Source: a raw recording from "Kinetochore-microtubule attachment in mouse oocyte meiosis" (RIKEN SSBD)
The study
The authors ask how the stability of kinetochore-microtubule attachments is regulated in time and space during meiosis I in mouse oocytes, including the roles of Aurora B/C kinases, the phosphatase PP2A-B56, BubR1 and Cdk1, and of bivalent stretching.

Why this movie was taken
It is one of a set of raw recordings from live oocytes, linked to an experiment with AZD1152, an Aurora B/C inhibitor. The archive says the drug was added 3 h after nuclear envelope breakdown, but the frame of addition is not recorded and the set may include untreated controls, so this oocyte's treatment is uncertain. It is one of two recordings in the session, probably the first of two consecutive parts. Left, confocal fluorescence: green, mEGFP-CENP-C (kinetochores); magenta, H2B-mCherry (chromosomes); maximum projection of 17 planes 1.5 µm apart, so depth is lost. Right: transmitted light, middle plane only. 43 frames, about 5.07 min apart, 0 to 212.8 min; stage at the first frame not recorded. 0.119 µm per pixel, 30 µm field. Smoothed, gamma 0.8, fixed contrast per channel, bleaching uncorrected. One frame is missing (black). Whole-field jumps are probably microscope re-centring.

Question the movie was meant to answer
How do the chromosomes and their kinetochores change in position, shape and arrangement over time in this oocyte, and is there any change that could relate to drug addition?

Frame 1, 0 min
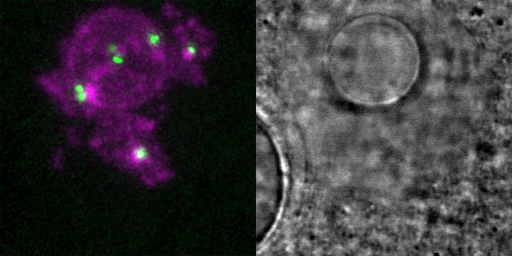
A mouse oocyte enters meiosis I with 20 bivalents, each a pair of homologous chromosomes joined by crossovers. H2B-mCherry marks their chromatin and mEGFP-CENP-C marks the centromeres on which kinetochores are built. After nuclear envelope breakdown, chromosomes normally condense and a spindle assembles without centrosomes. Sister kinetochores act as one unit, so homologues are pulled toward opposite poles. Aurora B/C kinases destabilise faulty microtubule attachments, while PP2A-B56 favours stable ones. AZD1152 would test that balance by inhibiting the kinases, if this oocyte received it.

Here the oocyte still appears to be in prophase arrest or only just leaving it. H2B-labelled chromatin is diffuse, spread through the nucleus and wrapped around an 11 µm sphere that transmitted light identifies as the nucleolus. The smooth area around it, bordered by granular cytoplasm, is probably nucleoplasm, although the envelope is not clearly resolved. CENP-C lies in only a handful of large spots, several beside dense H2B, so many centromeres are probably clustered at shared heterochromatin; projection may merge others. No separate bivalents are visible. If the recorded schedule applies, drug addition is still hours away. The second, bright-edged sphere may be an injection oil droplet.

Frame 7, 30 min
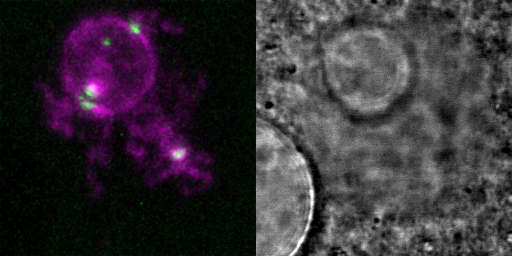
The oocyte is probably leaving prophase arrest: its chromatin is starting to condense, but separate bivalents are not yet visible. For the first 20 min or so, CENP-C foci stay compact, but two lying over the nucleolus move apart unevenly, from about 1.4 to 4.6 µm, and to 6.3 µm by 25 min. The brighter crosses the nucleolar face toward the dense chromatin mass on the rim, while the dimmer goes the other way. Foci on the near and far faces would do this if the nucleolus rolled, although independent drift could too.

By 25-30 min, foci beside that mass look elongated and fragmented, probably because clustered centromeres are beginning to separate, although motion during z-acquisition could smear them. Away from the nucleolus, H2B-labelled chromatin has become patchier and more strand-like, while a sharper shell about 11 µm across remains around the nucleolus. One outlying focus fades and is lost, perhaps by leaving the imaged depth or overlapping another.

The nucleolar edge blurs late, so either dissolution is starting or focus has shifted. The nucleus still excludes granular cytoplasm at 30 min, which supports an intact envelope until then. Nothing here points to the drug.

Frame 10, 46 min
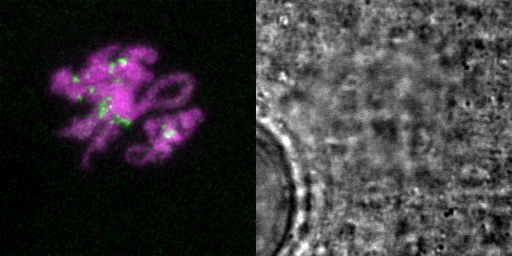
The oocyte has now committed to meiosis I: its nucleolus is gone and its chromatin is condensing into thick chromosomes. The fast step falls between 30 and 35 min, when the nucleolar sphere disappears and its H2B shell gives way to a compact mass. Because the shell is lost in the projection too, dissolution explains this better than a focus shift. Rising Cdk1 activity probably drives it. Envelope breakdown likely occurs around then: the envelope is not resolved, but the smooth nuclear area starts to turn granular at 35 min and more so by 41 min, as if cytoplasm were entering. In mouse oocytes the nucleolar remnant can outlast the envelope for a while [PMC11503394], so breakdown may come slightly earlier.

From 35 to 46 min condensation continues more gradually. Chromosome arms sharpen, and an open loop about 6 µm long emerges beside the mass, probably part of a bivalent whose homologues are held apart between crossovers, though overlapping arms could mimic it. CENP-C clusters break into many smaller foci by 46 min, so centromeres are dispersing from shared heterochromatin. Microtubules are unlabelled, so attachment cannot be judged.

If breakdown is near 33 min, scheduled drug addition falls near this recording's end, so these changes are probably normal maturation.

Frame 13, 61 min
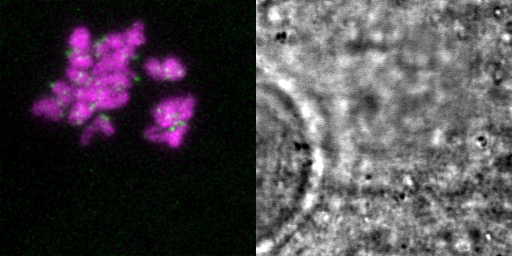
The oocyte's chromosomes are compacting into short, thick bivalents and beginning to separate, as expected in early prometaphase. Both open chromatin loops close gradually: the large one is a narrow hairpin by 51 min, is drawn back against the main mass by 56 min and is no longer distinct by 61 min, while the smaller one fills in. Condensin-driven shortening of the arms probably explains this, though rotation in projection could contribute. The main mass becomes knobbly, and by 61 min a two-lobed body about 5 µm long stands apart. It holds 8-9% of the projected H2B signal, against about 5% expected for one of 20 bivalents, so it is probably two overlapping bivalents. Its origin cannot be traced.

CENP-C clusters keep breaking into smaller, dimmer foci, several at chromatin margins. Dispersal of centromeres would lower their peak brightness, but bleaching may add to it. Some kinetochores may be meeting early spindle microtubules, which are unlabelled. Paired foci stretched along a common axis are not evident and no plate has formed, so biorientation cannot be inferred. Nothing suggests a drug response.

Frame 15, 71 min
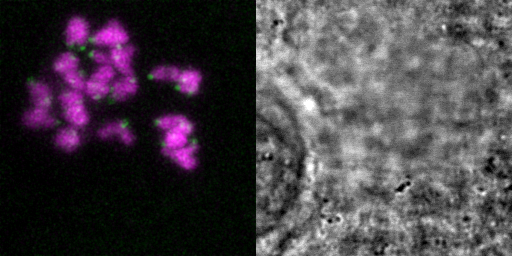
The oocyte's bivalents are now individualising and spreading apart, as expected in early prometaphase. Dark gaps first divide the main H2B mass by 66 min and widen by 71 min, separating rounded or two-lobed bodies, most probably bivalents. Further compaction and loss of contact probably contribute, and microtubules growing among the chromosomes may push them outward, as known from other mouse oocyte work, though none are labelled here.

CENP-C foci increasingly sit at chromosome ends and margins, fitting the telocentric mouse karyotype. Several face gaps between chromosomes, perhaps toward microtubules, but others face outward. In the neighbouring cluster, foci bunched between two chromatin bodies at 61 min give way to marginal foci as the cluster elongates.

The isolated two-lobed body lengthens from about 5 to 6 µm, its thinner arm coming to end in a CENP-C focus. Its H2B content stays near 9% of the total, too much for most single bivalents, so two overlapping bivalents sliding apart explain this better than kinetochores stretching one. No plate or shared axis exists, so biorientation remains unsupported; nothing suggests a drug response.

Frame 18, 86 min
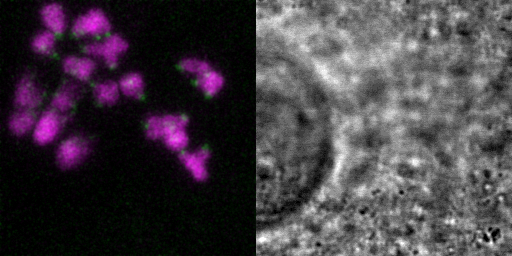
The oocyte's bivalents are spreading outward and leaving a nearly chromosome-free interior, as expected if a microtubule ball is expanding among them. In other mouse oocytes, chromosomes then move along the spindle surface into a ring, the prometaphase belt [PMC12457643]. The open arc seen here could be its start, although projection hides the true geometry and microtubules are unlabelled. The chromosome group widens from about 21 to 25 µm, and the gap between the main group and the isolated two-lobed body grows from roughly 1.6 to 4 µm, mostly by 76 min. The nearby sphere also shifts and may displace chromosomes.

Spreading is not uniform: a small V-shaped bivalent moves toward the neighbouring cluster by 76 min and probably joins it, while that cluster's lower part pulls away. Several CENP-C foci now face inward, perhaps toward microtubules. The isolated body, probably two overlapping bivalents, turns but barely lengthens, giving no support for kinetochore pulling. Hazy, smeared chromosomes where the sphere overlaps them are probably blurred by it, not stretched. Biorientation and a drug response remain unsupported.

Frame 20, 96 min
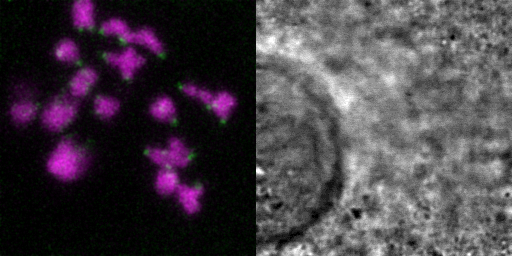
The oocyte's bivalents continue to spread, and more of them now show their individual shape. The group lengthens from about 21 to at least 25 µm, partly cropped by the field edge, while its width barely changes. Two neighbouring rounded bivalents separate steadily, from about 3 to nearly 7 µm between centres. Expanding microtubules remain a plausible cause, but are unlabelled.

Some bivalents taper toward CENP-C foci. A cross-shaped body in the lower cluster carries foci on opposite arms whose spacing grows from roughly 4.6 to 5.4 µm. It stands where the small V-shaped bivalent joined the cluster, so it is probably that bivalent overlapping another, and the wider spacing says little about tension. The isolated body also spreads, from about 6 to 7 µm, and by 91-96 min looks like a thin rod touching a rounded bivalent, with about four foci between them. Two bivalents shifting past each other would explain this without kinetochore pulling.

These axes are not shared, so collective biorientation is unsupported, and nothing suggests a drug response.

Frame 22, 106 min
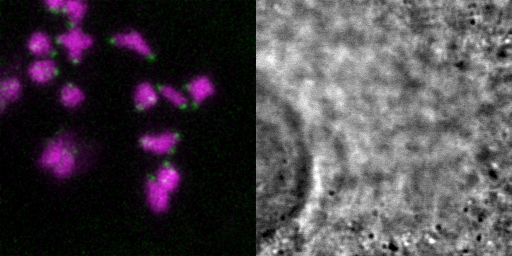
The oocyte's bivalents are still moving and turning independently, as expected in prometaphase before stable biorientation. The two rounded bivalents facing each other across the chromosome-poor interior move from nearly 7 to about 8.7 µm apart by 101 min, then hold. An expanding microtubule mass could push them outward, but it remains unlabelled.

The isolated body comes apart by 106 min into a thin rod with CENP-C at both ends, about 3.7 µm apart, and a rounded bivalent with its own foci. The two had been overlapping, so the spread of this pair reflects relative movement rather than tension within a bivalent.

In the lower cluster, the cross-shaped body, probably another overlapping pair, becomes narrower as its outer foci come closer, from roughly 5.4 to 4 µm, while its lower neighbours swing around each other. In the upper group, a bent bivalent frees itself from its neighbour with terminal foci steady near 5 µm, so crossovers probably still link the homologues. No shared axis or drug response is evident.

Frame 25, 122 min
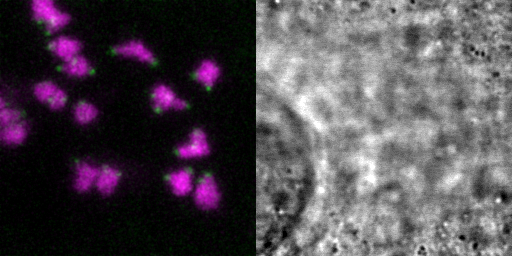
The oocyte's bivalents still reorient individually around a chromosome-poor interior, as expected about 90 min after probable envelope breakdown. They form a more closed, uneven ring, which would fit a prometaphase belt around an unlabelled microtubule mass, though projection cannot prove it.

Bivalents turn past each other within 5 min. In the lower cluster, one bivalent swings from one side of its neighbour to the other, ending beside it. The body above opens at 111 min into two lobes, each with foci at its ends, then closes into a V by 117 min. Two bivalents crossing in projection would explain this, so the V is not a bent bivalent under tension. The bent bivalent of the upper group instead keeps its axis, with terminal foci steady near 5 µm; stable attachments to opposite poles could explain this, but so could its fixed shape.

The upper cross-shaped body also opens into two lobes, probably two overlapping bivalents, and the hazy mass beside the sphere resolves into two bodies as it moves clear. No plate, shared axis or drug response appears.

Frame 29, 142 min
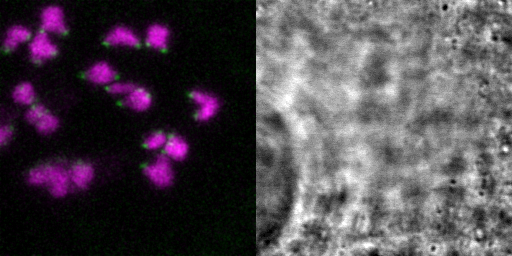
The oocyte's bivalents are rearranging along the ring, and some kinetochores now turn toward its interior. The upper rounded bivalent approaches the bent one steadily, from about 8.7 to 4.1 µm between centres, slowing after 137 min. Transport along unlabelled microtubules is a likely cause. Between 132 and 137 min the bent bivalent's CENP-C foci draw in from about 5.2 to roughly 3.5-4 µm and both come to face inward, arms outward.

In the lower cluster, the V-shaped body separates by 127 min into a short rod and a curved bivalent, each with its own end foci. The curved one moves outward to the ring by 132 min and turns both foci inward too. In other mouse oocytes this geometry accompanies the prometaphase belt; shortening argues against stable stretching here.

One upper bivalent holds its axis and about 4 µm spacing throughout, and by 142 min several neighbours lie roughly parallel. Early biorientation could explain this local order, but other axes still differ and no plate exists. Nothing suggests a drug response.

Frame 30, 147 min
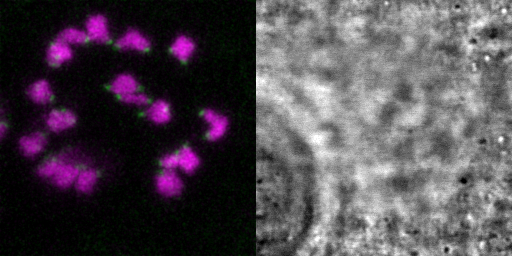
The oocyte is still sorting its bivalents into a ring, and the upper arc closes further as neighbouring bivalents slide together. If identities hold across 5 min, the nearest upper-left bivalent and the bent one approach from about 8 to 4.5 µm between centres, while the bent one parts from the rounded bivalent it had just neared (roughly 4.3 to 6 µm). That approach was therefore not lasting. Along this arc most CENP-C foci face inward and arms outward, as does the V-shaped bivalent, whose foci stay near 2.8 µm apart. This strengthens the prometaphase-belt reading, with kinetochores probably contacting unlabelled microtubules inside.

Among the three bivalents projected within the ring, the thin one slides 1-2 µm along its own axis, revealing foci at both ends, 3.7 µm apart. Its longer-held neighbour keeps its axis and about 4 µm spacing. Sliding along shared microtubule bundles would fit. None stretches, so stable biorientation remains unproven, and nothing suggests a drug response.

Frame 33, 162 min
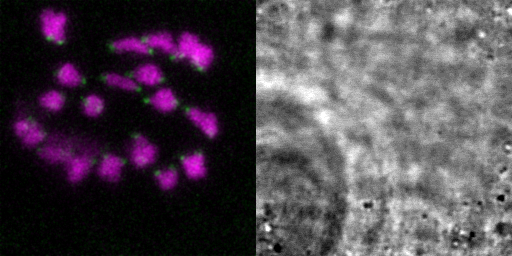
The oocyte's bivalents are beginning to share an orientation locally, which would fit microtubules starting to organise into a bipolar spindle, although none are labelled. The thin bivalent slides about 4 µm past its rounded neighbour, fastest at 152-157 min, and emerges on the other side. Because it keeps its axis, transport along parallel microtubules is more likely than tumbling.

By 162 min these two, the rounded bivalent beside them and the rod above have CENP-C foci at both sides or ends on axes within roughly 15° of one another. The thin bivalent's foci sit about 4.4 µm apart, up from 3.7 µm, and the rod's stay near 4.5 µm. The V-shaped bivalent straightens by 157 min, its foci probably moving from 2.8 to about 4 µm apart. Opposing pull would explain this, but so would rotation.

The upper arc's closure was temporary: its left bivalent detaches by 152 min and ends about 9 µm from the rod. The lower-right cluster also splits apart. No plate has formed, and nothing suggests a drug response.

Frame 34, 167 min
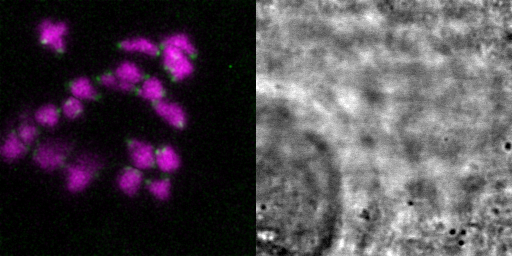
The oocyte's bivalents draw together into a curved row around a clearer interior, still sorting rather than forming a plate. The small rounded bivalent inside the ring joins the arc, going from about 4.4 to 2.5 µm from its nearest upper-left neighbour, and that neighbour closes on the central rounded bivalent (9.3 to 5.7 µm). At lower right, four bivalents regroup, one pair closing from about 6.3 to 3.2 µm. Because these are relative movements, a whole-field shift cannot explain them; transport along unlabelled microtubules probably does.

The thin bivalent again overlaps its rounded neighbour, reversing roughly 2 µm of its earlier slide, so that passage was not lasting. Both keep their axes, and their CENP-C foci stay about 4.5 µm apart, supporting sliding along parallel microtubules over tumbling. Yet many axes run along the row, whereas biorientation on a metaphase plate would place them across it. Clear sustained stretching is absent, and nothing suggests a drug response.

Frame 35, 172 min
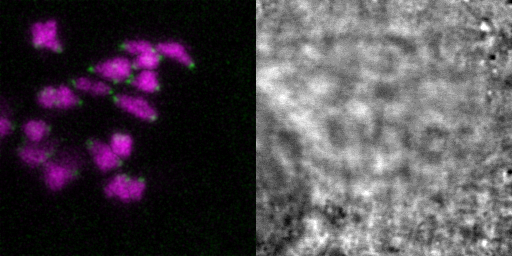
The oocyte's upper bivalents are sorting into a more parallel array, which probably reflects microtubules gaining a common direction as the spindle becomes bipolar, although they remain unlabelled. The thin bivalent clears its rounded neighbour, with CENP-C foci still about 4.5 µm apart and its axis kept. Yet that neighbour now looks elongated, over 5 µm long including its end foci, with extra foci, so probably a second bivalent has moved onto it. How far the thin one slid therefore cannot be measured.

The rod-shaped bivalent below turns toward the same axis, and its terminal foci separate from about 4 to 5 µm. Opposing kinetochore pull would fit, but one interval cannot exclude tilting into the projection plane. The upper-right cluster also opens to reveal another similarly angled rod. Most upper axes now lie within roughly 20° of each other, and several bivalents lie side by side. At the other end of this array, two rounded bivalents overlap.

The lower bivalents are less ordered: one swings around its neighbour, and another pair closes from about 3.6 to 2.2 µm. No plate has formed, and nothing suggests a drug response.

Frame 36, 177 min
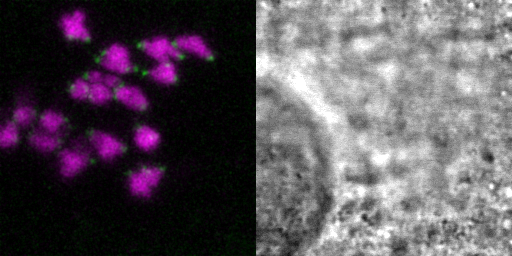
The oocyte's upper bivalents are crowding together while keeping similar axes, which fits congression along partly aligned but unlabelled microtubules. The two overlapping bivalents on the left and the rod slide toward each other, from about 9 to 5.5 µm between the pair's middle and the rod. The pair comes to overlap the thin bivalent, whose foci stay near 4.4 µm apart. The thin one stays about 3 µm from the central body, so it is being met by new neighbours rather than sliding back. The outlying upper-left bivalent, both CENP-C foci facing the array, nears the central body (9 to 6 µm), which itself shows two foci on each side and is probably two bivalents. This is not simple closure: the central body parts from its lower-right neighbour (4 to 6 µm).

The rod keeps its axis, but its foci seem to fall from about 5 to 3.6 µm, so the earlier lengthening was not clearly sustained. Tilt, fluctuating pull or confusion with foci of the arriving pair could explain this.

Below, two adjacent bivalents separate (2.4 to 4.7 µm). One holds its foci about 4.2 µm apart, close to the upper axis, so order may be spreading. Lower-left bivalents are hazy where the refocused sphere overlaps them. No plate or drug response appears.

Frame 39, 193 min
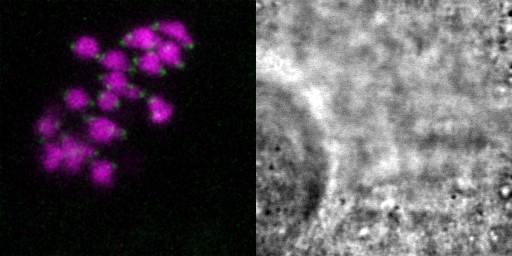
The oocyte's bivalents are turning into alignment as they gather, the clearest hint so far that a bipolar spindle is organising, although microtubules remain unlabelled. The group shortens from about 27 to 23-24 µm as lower-left bivalents move inward, mostly after 182 min, and the clear interior narrows. By 193 min at least six bivalents, now including two in the lower half, carry CENP-C foci on opposite sides along axes within roughly 15° of one another. These axes lie mostly across the elongated group, as expected for biorientation, whereas at 167 min many ran along it.

Alignment is not accompanied by uniform stretching: these foci sit about 3-4.3 µm apart, no farther than before. The central body separates into two such bivalents by 187 min. The rod lengthens again (3.6 to about 4.4 µm between foci), holds through 187 min, then appears short and rounded, probably by tilting in depth or losing tension. The lower-left bivalents remain clumped and hazy.

This is only a loose, plate-like array. With scheduled drug addition still probably about 20 min away, normal spindle assembly explains it best.

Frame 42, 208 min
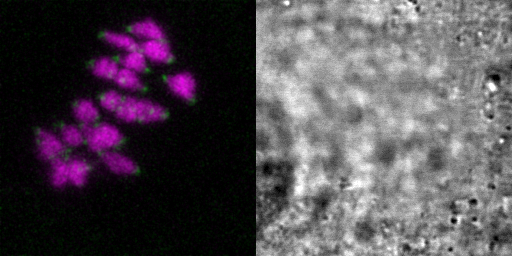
The oocyte's bivalents are now lining up side by side across most of the group, which fits a spindle gaining two poles, although its microtubules are unlabelled. At 198 min the upper row and lower-left bivalents are still split around a gap. The gap narrows by 203-208 min, leaving a loose band about 22 µm long. Most resolved upper bivalents and an elongated lower one lie roughly across it, with CENP-C foci gathering on its two flanks, strengthening the case for biorientation.

The central 8 µm body is not a stretched bivalent: it has up to eight foci, forms from neighbouring bodies and holds about 15% of the H2B signal, so roughly three bivalents overlap in it. The rod that had looked rounded cannot be followed and has probably joined this body. The bivalent lying off the band, with end foci about 4 µm apart at 198 min and then 4.4-4.9 µm, more likely came out of the upper-right cluster, which was nearer. An upper pair overlaps, then separates again.

The lower-left bivalents sharpen as the sphere recedes but remain crowded, and one bivalent still lies off the band, so congression is incomplete. No abrupt change suggests a drug response.

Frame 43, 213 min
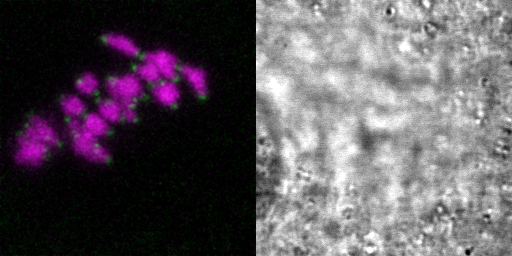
The oocyte ends this recording with its bivalents still congressing: the array turns and loosens in places rather than tightening into a metaphase plate. Its long axis rotates by about 24° and it lengthens by nearly 2 µm, while resolved elongated bivalents turn much less, at most about 15°. Rotation of the nascent spindle or of the whole oocyte probably contributes, with bivalents also sliding past one another, although microtubules are unlabelled.

At one end, the bivalent that lay off the band reaches its neighbours' edge with its foci still about 4.3 µm apart. At the other, a gap of over 1 µm opens beside the lower-left clump, and an upper bivalent protrudes. The central 8 µm body is no longer seen as one piece, supporting overlap. Many bivalents keep CENP-C foci on opposite sides, so biorientation is plausible, but stretching is not general.

If breakdown was near 33 min, scheduled drug addition falls only now, so this rearrangement cannot be assigned to AZD1152; any response would belong in the probable second part.

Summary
The oocyte leaves prophase arrest, condenses its 20 bivalents and begins sorting them for meiosis I. At first its chromatin surrounds the nucleolus, and CENP-C lies in a few large spots, probably clustered centromeres. The nucleolus disappears at 30-35 min and granular cytoplasm begins to fill the nuclear area by 35-41 min, so nuclear envelope breakdown is probably close by. CENP-C clusters break into many small foci by 46 min. The bivalents compact and individualise by 61-71 min, then spread around a chromosome-poor interior.

By 122-147 min they form an uneven ring, and many kinetochores along its upper arc turn inward, resembling the prometaphase belt known from other mouse oocytes [PMC12457643]. From 162 min neighbouring bivalents share axes. By 193-208 min they gather into a loose band about 22 µm long, with many CENP-C foci on opposite flanks. This fits a spindle becoming bipolar, though microtubules are unlabelled. At 213 min the band turns and loosens in places, so congression remains incomplete.

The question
The movie answers the first half partly. It shows clearly that diffuse chromatin becomes separate bivalents (0-71 min), which spread (71-96 min), form a ring-like arrangement (122-147 min) and then a partly aligned band (162-208 min). Attachment and stable biorientation remain inferred: projection hides depth, and foci on resolved bivalents mostly stay 3-5 µm apart without general stretching. Several bodies that seemed to stretch or bend were overlapping bivalents. In another oocyte of the same session, also of uncertain treatment, some bivalents were parallel rods with foci about 6 µm apart roughly 135 min after nucleolar loss. Here that state is not reached by 180 min, so oocytes differ in pace, or this one is slow.

It does not answer the drug question. No change suggests a response, and if breakdown was near 33 min, scheduled addition falls only at about 213 min. The final rearrangement cannot be assigned to AZD1152, and the oocyte may be an untreated control.

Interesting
1. A thin bivalent slides about 4 µm past its neighbour along its own axis (147-162 min), then about 2 µm back by 167 min, with foci about 4.5 µm apart from 162 min. This could be transport along parallel microtubules before stable end-on attachment. Confidence is moderate; later movements are confused by overlapping neighbours. Test with labelled microtubules, 3D tracking and CENP-E inhibition.

2. Many bivalents align (162-208 min) without a general increase in kinetochore spacing. Spindle organisation may orient bivalents before strong tension develops; in other mouse oocytes the spindle becomes bipolar before kinetochores attach stably [PMC12214816], and its elongation then stretches the bivalents [PMC12457643]. Confidence is moderate for alignment but low for tension, since tilt alters projected spacing. Test with 3D inter-kinetochore distances, cold-stable microtubules and brief microtubule depolymerisation.

3. CENP-C clusters seem to loosen at 25-30 min, just before the nucleolus vanishes, and continue dispersing afterwards. Loss of centromere clustering may begin independently of nucleolar dissolution, perhaps as Cdk1 activity rises. Confidence is low, as acquisition motion may mimic early loosening. Test with faster imaging of CENP-C, heterochromatin, nucleolar and envelope markers, with graded Cdk1 inhibition.

